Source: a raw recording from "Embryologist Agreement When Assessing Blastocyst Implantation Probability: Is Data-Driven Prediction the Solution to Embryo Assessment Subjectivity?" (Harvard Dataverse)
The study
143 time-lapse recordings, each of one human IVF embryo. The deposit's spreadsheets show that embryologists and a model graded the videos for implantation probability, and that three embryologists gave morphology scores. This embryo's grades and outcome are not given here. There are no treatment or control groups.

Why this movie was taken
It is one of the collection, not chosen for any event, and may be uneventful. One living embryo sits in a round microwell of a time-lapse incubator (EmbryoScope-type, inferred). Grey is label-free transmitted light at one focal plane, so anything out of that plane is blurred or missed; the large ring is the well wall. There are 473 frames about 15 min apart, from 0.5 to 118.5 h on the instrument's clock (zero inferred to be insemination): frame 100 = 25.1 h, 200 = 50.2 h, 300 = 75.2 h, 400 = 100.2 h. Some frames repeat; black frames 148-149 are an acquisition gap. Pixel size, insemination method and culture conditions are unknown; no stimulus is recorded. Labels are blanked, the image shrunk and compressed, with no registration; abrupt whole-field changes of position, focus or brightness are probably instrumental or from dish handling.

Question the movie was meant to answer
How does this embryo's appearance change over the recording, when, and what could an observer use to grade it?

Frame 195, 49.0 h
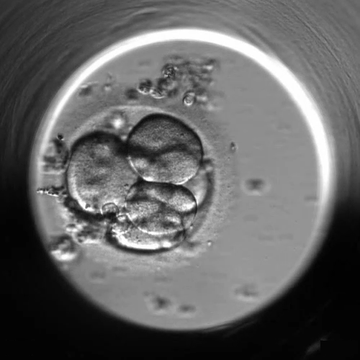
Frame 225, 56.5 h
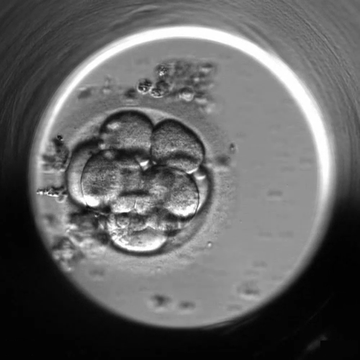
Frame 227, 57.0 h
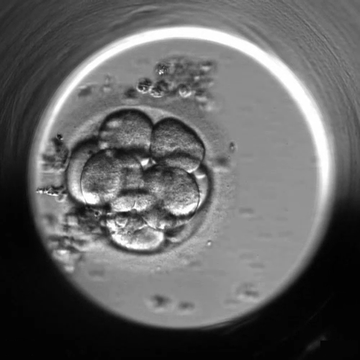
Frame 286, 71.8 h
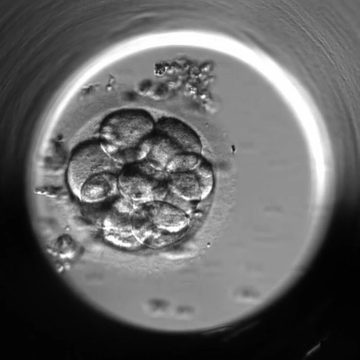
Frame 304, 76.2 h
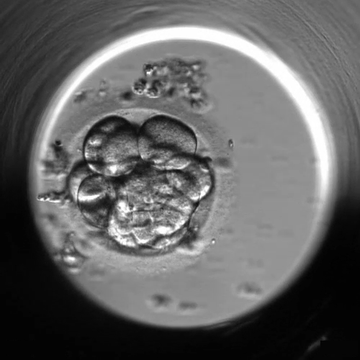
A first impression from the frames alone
Division order repeats across two cleavage rounds, and the lag grows: the upper lineage is last each time. Seen: in the third round the lower cells have new boundaries by about 46-47.5 h, the left cell divides near 49.2 h and the upper cell is last at 50.8-51.0 h. In the fourth round the lower cells again go first (67.2-68 h), central and right cells follow (70.5-71.2 h), and the two upper cells, which hold much the same position in between, are last (77.0-77.5 h). The spread grows from roughly 5 h to roughly 10 h, yet the two upper sisters still divide within about half an hour of each other, about 26 h after their birth. Established: sister blastomeres often divide close together. Inference: cycle length is partly inherited within a lineage, through cytoplasm, DNA content or a chromosome error shared by sisters. Within-embryo lineage order could be a grading feature that whole-embryo time points miss. Overlap makes the lower-cell lineage uncertain.

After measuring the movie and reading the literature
Slowest embryo cell's daughters also divide late
In one IVF embryo the last of four early cells to divide produced two daughters that, about 26 hours later, were the last cells clearly seen to divide; published cell-by-cell tracing already describes such ordering, and overlapping cells leave it unproven that they were last of all.

A human embryo's cells do not divide in unison. The question was whether one branch of this embryo's family tree is last in two successive rounds, and whether that is unusual.

What could not be shown comes first. Being last of all eight cells requires dating both left cells, and neither could be dated. They overlap; something changes at 71-73 h, but it may be one cell sliding over another, and two left outlines remain up to compaction. Circle fits meant to settle this failed, one on its own control, and a motion trace did not detect even known divisions. A single focal plane could hide a later division.

What is seen holds for one lineage in one embryo. From the 4-cell stage the lower cells gain boundaries at about 46.3-47.5 h, the left cell splits at 49.2 h and the upper at 50.8-51.0 h. The upper cell's two daughters keep place and outline until 76 h, then split at 77.0 and 77.3-77.5 h. Other clearly seen fourth-round boundaries appear earlier, from about 67 to 71.3 h. The visible spread grows from under 5 h to about 10 h.

The economical reading is that lateness accumulates: about 4 h of the later lag exists at the pair's birth, and a longer cycle of its own supplies the rest. The cause is untested. An inherited slow state is not demonstrated: the upper cell took about 16 h in the third round, but its probable left sister took about 14.5 h (sisterhood inferred). Nothing here bears on DNA content or chromosomes. If sister pairs move as units, the rank would repeat by chance in 1 of 4 embryos.

None of three other movies could be scored over both rounds. TETT_1282 leans against simple persistence, since the second 2-cell divider's daughters lead the next round. KOHP_1370 has two late cells of unknown lineage; LIDI_1272 was unresolved.

The source record says nothing about lineages, and its paper was not openly available. The phenomenon is in print. PMC5081708 traced blastomeres to 16 cells and found non-random order by lineage, with division periods averaging 5.1 then 9.6 h in one common cleavage type. The same tables show that one daughter of the latest 4-cell blastomere usually has a short cycle, which argues against general inheritance of slowness. PMC7571684 clusters early with early and late with late across the same rounds, and PMC11151110 cites persistence for the leading lineage.

This is known behaviour. Multi-plane tracing over many of the 143 recordings would be needed to ask whether cycle length, corrected for birth time, is inherited.

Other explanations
1. Inherited slow cycle in the upper lineage beyond late birth (about 35% that it contributes). For: the upper cell's cycle is about 16 h (34.8 to 51 h) against about 12 h for lower cells, then about 26 h in both daughters. Against: its probable left sister took about 14.5 h; and in PMC5081708 the faster daughter of the last 4-cell blastomere (2:2:1) has one of the shortest mean cycles (20.2-22.8 h), so a late parent does not generally give slow daughters. Needed test, not possible here: mother-daughter cycle correlation over many traced embryos.
2. Chance (about 25% as the whole account of rank repeating). If the four sister pairs move as units, the last cell's daughters would be the last pair in 1 of 4 cases by chance; if all eight cells were independent, 1 of 28. The pattern was picked after looking. Against: published order is non-random.
3. Shared aneuploidy or DNA damage (below 10%). For: association with whole-embryo timing (abstract of PMC12477988 only). Against: no ploidy data; both upper cells divided normally in the image and the embryo became an expanded blastocyst.
4. Hidden later division, so the upper pair only seems last (about 35%). For: left cells undated. Against: shape change at frames 282-289 fits a left division near 71-72 h.
5. Recording artefact making the boundaries (below 3%): they persist and are away from gaps.
Rivals 1, 2 and 4 overlap with the main reading and do not sum with it.

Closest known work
Nearest: PMC5081708, opened. 101 human embryos filmed every 15 min; blastomere cycles traced to 16 cells, 68 without early abnormality. Same: cycle inequality within lineages, non-random sequence in rounds 3 and 4, division period widening from cycle 3 to 4 (EM 5.1 to 9.6 h). The last 4-cell blastomere (2:2) is last in 84.2% of ME and 65.5% of EM embryos; its descendant 2:2:2 takes the 15th (last) division in 42.1% and 34.5%. Differs: cohort statistics; order becomes less predictable each round; the other daughter, 2:2:1, has a short mean cycle, unlike the near-synchronous slow pair here.

PMC11151110, opened in part: the larger 2-cell blastomere divides first in 68.7% of 83 embryos. Citing Junyent et al. 2024, it says the first divider's daughters tend to divide first at the 4- and 8-cell stages: the same persistence from the leading end. Junyent 2024 was not found open.

PMC7571684, opened by passages: 143 fertilised oocytes with marked blastomeres. Clusters pair early third-round with early fourth-round order (mean ranks 1.69, 2.23) and late with late (3.28, 6.41). Differs: marker-bearing cells, aimed at fate.

Left as new: only one more embryo's timings; at most, two slow sisters dividing within about 0.5 h of each other, which is within the published spread.

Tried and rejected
Frame-difference activity by region: the only peak flagged was the shift at frame 226 in the lower region; known divisions were not flagged, so the test fails its positive control. Gradient-maximising circle fit: capped score saturated, left radii at or just above the search limit; discarded. Edge-traced circle fit: acceptable for isolated third-round cells, unstable for overlapped cells and for its upper-left control. Its left-cell radii fell from 30.6 (frame 281) to 25.7 and 25.3 (284, 287), which would fit a left division, but also ranged 21-33 before that, so not used. Search for any division after frame 309: no clear furrow before compaction, a weak negative. Whole-order ranking in three other movies: untraceable through both rounds.

